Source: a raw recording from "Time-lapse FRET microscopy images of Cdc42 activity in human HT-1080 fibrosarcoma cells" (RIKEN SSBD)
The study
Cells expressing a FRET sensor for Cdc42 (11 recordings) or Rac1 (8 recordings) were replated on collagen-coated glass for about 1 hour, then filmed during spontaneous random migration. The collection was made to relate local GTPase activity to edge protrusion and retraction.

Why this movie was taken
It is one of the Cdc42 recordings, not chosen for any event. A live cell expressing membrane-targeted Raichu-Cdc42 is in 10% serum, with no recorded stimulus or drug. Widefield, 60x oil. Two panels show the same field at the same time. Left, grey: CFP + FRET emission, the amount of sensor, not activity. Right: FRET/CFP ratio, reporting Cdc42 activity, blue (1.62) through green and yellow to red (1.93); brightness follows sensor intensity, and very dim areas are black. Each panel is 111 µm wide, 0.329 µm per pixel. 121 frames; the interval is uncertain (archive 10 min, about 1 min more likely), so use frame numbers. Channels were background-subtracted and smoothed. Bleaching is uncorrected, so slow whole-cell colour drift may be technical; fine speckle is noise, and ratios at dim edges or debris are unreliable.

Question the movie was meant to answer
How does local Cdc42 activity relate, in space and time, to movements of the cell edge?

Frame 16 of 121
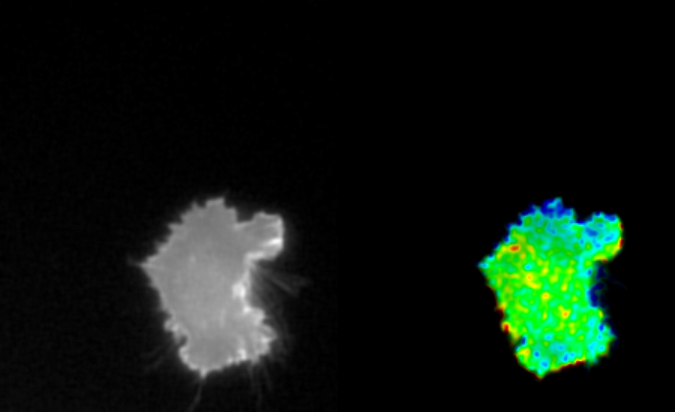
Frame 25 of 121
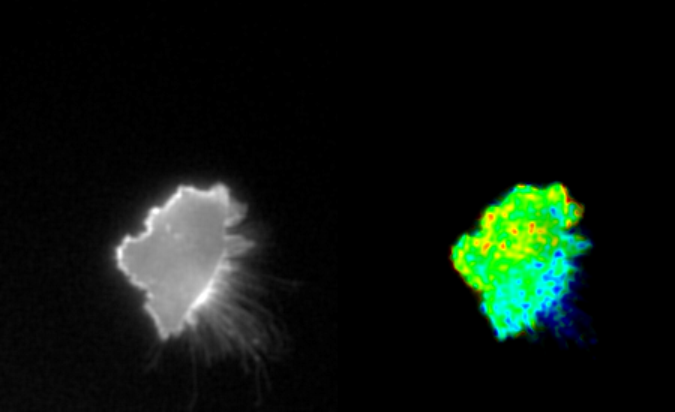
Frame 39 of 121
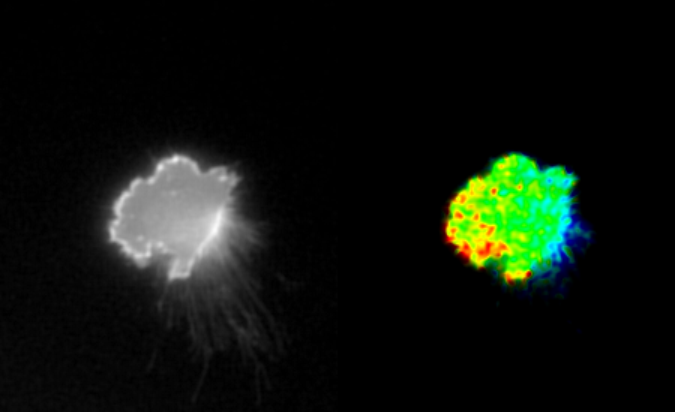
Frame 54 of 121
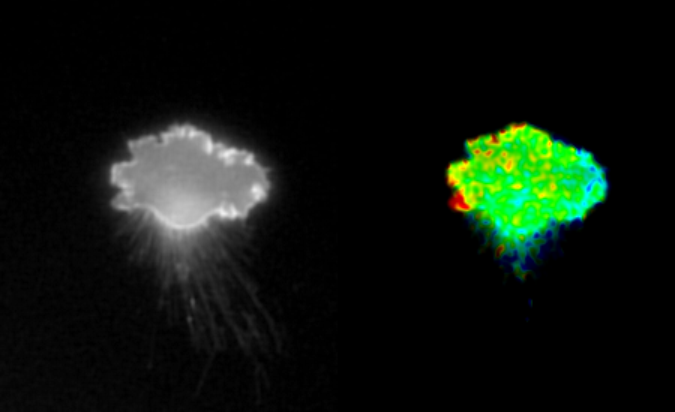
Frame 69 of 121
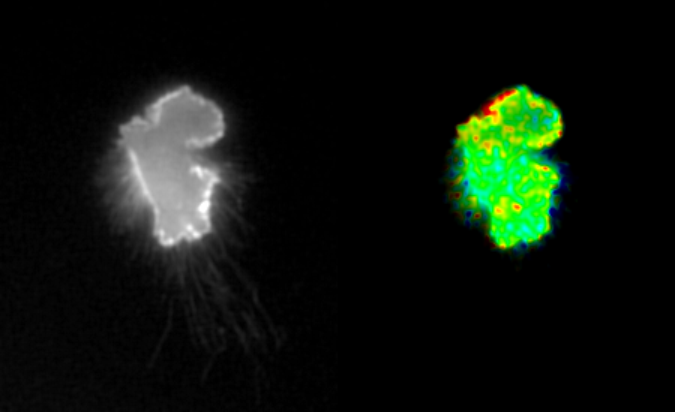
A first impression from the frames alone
Cdc42 activity seems to swing back and forth between two opposite sides at a roughly regular interval. Seen: the high-ratio side is left around frames 18-21, right near 28, left 35-42, right near 49, left 55-59, upper right 66-69, left 73-79, right/top near 83, left 86-93, right and top 97-100, left near 107, right 110-117 and left again by 121. By eye, left-side episodes recur about every 15-20 frames with right-side episodes between them. The notes describe many separate front swaps but not a recurring rhythm. Established: Cdc42 oscillates between the two poles in fission yeast, and competition for shared activators with delayed inhibition can produce such swings. Inference: the cell may contain a noisy two-ended polarity oscillator instead of choosing fronts independently at random. The sheets sample frames unevenly and one cell gives only about six cycles, so the rhythm could be chance.

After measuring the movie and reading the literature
One cancer cell swings Cdc42 side to side
In one of four crawling cancer cells examined, Cdc42 activity and the cell's own sideways motion swung between a strongly active left flank and a near-balanced state about every 18 frames, most regularly in the first half, and Cdc42 followed the movement rather than leading it.

First, what is missing. The rhythm appears in 1 of 4 cells: the same analysis of three other Cdc42 cells found none, and the remaining 15 recordings could not be opened. Nothing was perturbed, so cause and mechanism are untested.

In this one HT-1080 cell the rhythm itself is measurable. The cell took a zigzag path, and its Cdc42 ratio gradient across the direction of travel dipped left at frames 21, 40, 60, 76 and 93, with right-most points between. Smooth non-oscillating noise of matched persistence rarely alternates so well: p is 0.008 to 0.018 with the axis left free. Correcting for four cells leaves about 0.03-0.07 (inference), and only about six cycles were seen. Regularity also fades: the return peak of the autocorrelation is 0.52 in frames 1-60 but 0.15 in frames 61-121. The period is loosely fixed, 17-22 frames by different measures, with a broad second spectral peak near 27, and the frame interval is uncertain.

Could the processing have made it? The ratio was read back from colour and averaged into a single vector. The swing survives mask erosion, correction for sensor amount and removal of a static field map, and the halves of each image agree. A delay between the two colour channels would create a false gradient in the direction of motion at the rim, but in simulation it does not reproduce the interior signal. Any single axis makes a wandering pattern look two-sided: my vector measure of 'standing' alternation is no higher than chance (p = 0.18), so a two-pole pattern is not established.

The original description needs narrowing. The swing is lopsided: left episodes are strong, most right ones near balance, and the left episode near 107 is very weak.

Sideways velocity carries the same rhythm, and Cdc42 polarity trails velocity by about 1.3 frames and protrusion by about 2.5. The simplest reading is that flank lamellipodia alternate and Cdc42 marks the active one. The lag does not favour a Cdc42 clock but cannot exclude it.

The source paper already describes back-and-forth cells with laterally spreading protrusions, and protrusion before Cdc42, without a left-right period in the parts read. The nearest result opened is out-of-phase oscillation of opposite lamellipodia in melanoma cells on patterned fibronectin; zigzag crawling is known in microglia, amoebae and keratocytes. What is left as new is one cell in which Cdc42 activity was recorded through such alternation without patterning. The next test is the same spectrum on the unopened recordings, then optogenetic perturbation of Cdc42 to see whether the phase resets.

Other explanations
1. Chance regularity of a persistent random walk, noticed because it looked regular: about 27%. For: about 6 cycles, 0 of 3 other cells, weaker second half; p = 0.008-0.018 becomes about 0.03-0.07 after correcting for 4 cells (inference). Against: surrogate tests.
2. Autonomous two-pole Cdc42 oscillator driving the swings, as in fission yeast: about 5%. For: antiphase flanks. Against: Cdc42 lags motion. A standing pattern is no evidence for it: the polarity-vector standing index, 0.98, is not above surrogates (median 0.88, p = 0.18).
3. Technical: about 3%. A simulated delay between the two channels of 3% of a frame gives a false gradient correlated with the real one (r 0.70), but only 0.006 against 0.038 over the whole cell, and 0.002 against 0.026 with r -0.11 in the interior. At 10% it could supply about half of the whole-cell swing, but still not the interior one. Shading and drift are excluded. The constant leftward offset may be technical; mean x is negative in all four movies.

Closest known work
Nearest: PMC5436877 (opened), describing melanoma cells on fibronectin-coated posts (Park et al. 2017) with two opposite lamellipodia oscillating out of phase, read by PI3K hot spots, and a Rac-Rho-ECM model. Same: alternation of competing fronts. Different: cell type, reporter, patterned substrate, alternation at opposite cell ends instead of across net travel.
PMC4669460 (opened): same cell line and sensor, probably the same data; back-and-forth cells, lateral protrusion waves and protrusion before Cdc42 are the same; no period of polarity.
PMC3110194 (opened): zigzag crawling of microglia, with Dictyostelium oscillatory states and keratocyte lateral oscillation discussed; no Cdc42.
PMC6705860 (opened): microglial zigzag with alternating ruffle zones; no GTPase.
Abstracts only: PMC7153896 (quasi-periodic reversals on microlanes), PMC11259211 and PMC7464287 (fission yeast Cdc42 oscillation), PMC7380942 (Rac1/Rho oscillations in migrating cells).
Left as new: Cdc42 activity measured through such an alternation in one freely migrating HT-1080 cell on unpatterned collagen.

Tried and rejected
Edge effect (4 um erosion, r 0.96); sensor-amount effect (erosion plus intensity regression: r 0.94, lag-9 -0.51, lag-18 +0.29), static shading map (-0.44, +0.30), stage drift (0.3 px or less from frame 61 onward; earlier frames not tested), and whole-cell ratio or grey rhythm, with none at 18 frames. Area has an autocorrelation of -0.46 at lag 18, not a positive peak. Two-channel delay: rejected as the main cause.
Withdrawn from my first draft: that the pattern is specifically 'standing' (index 0.92 by angle); surrogates do nearly as well.
Not used: the RBF likelihood test for smoothed velocity, which was degenerate. The y component is less rhythmic: its oscillator gain against RBF is -0.6.

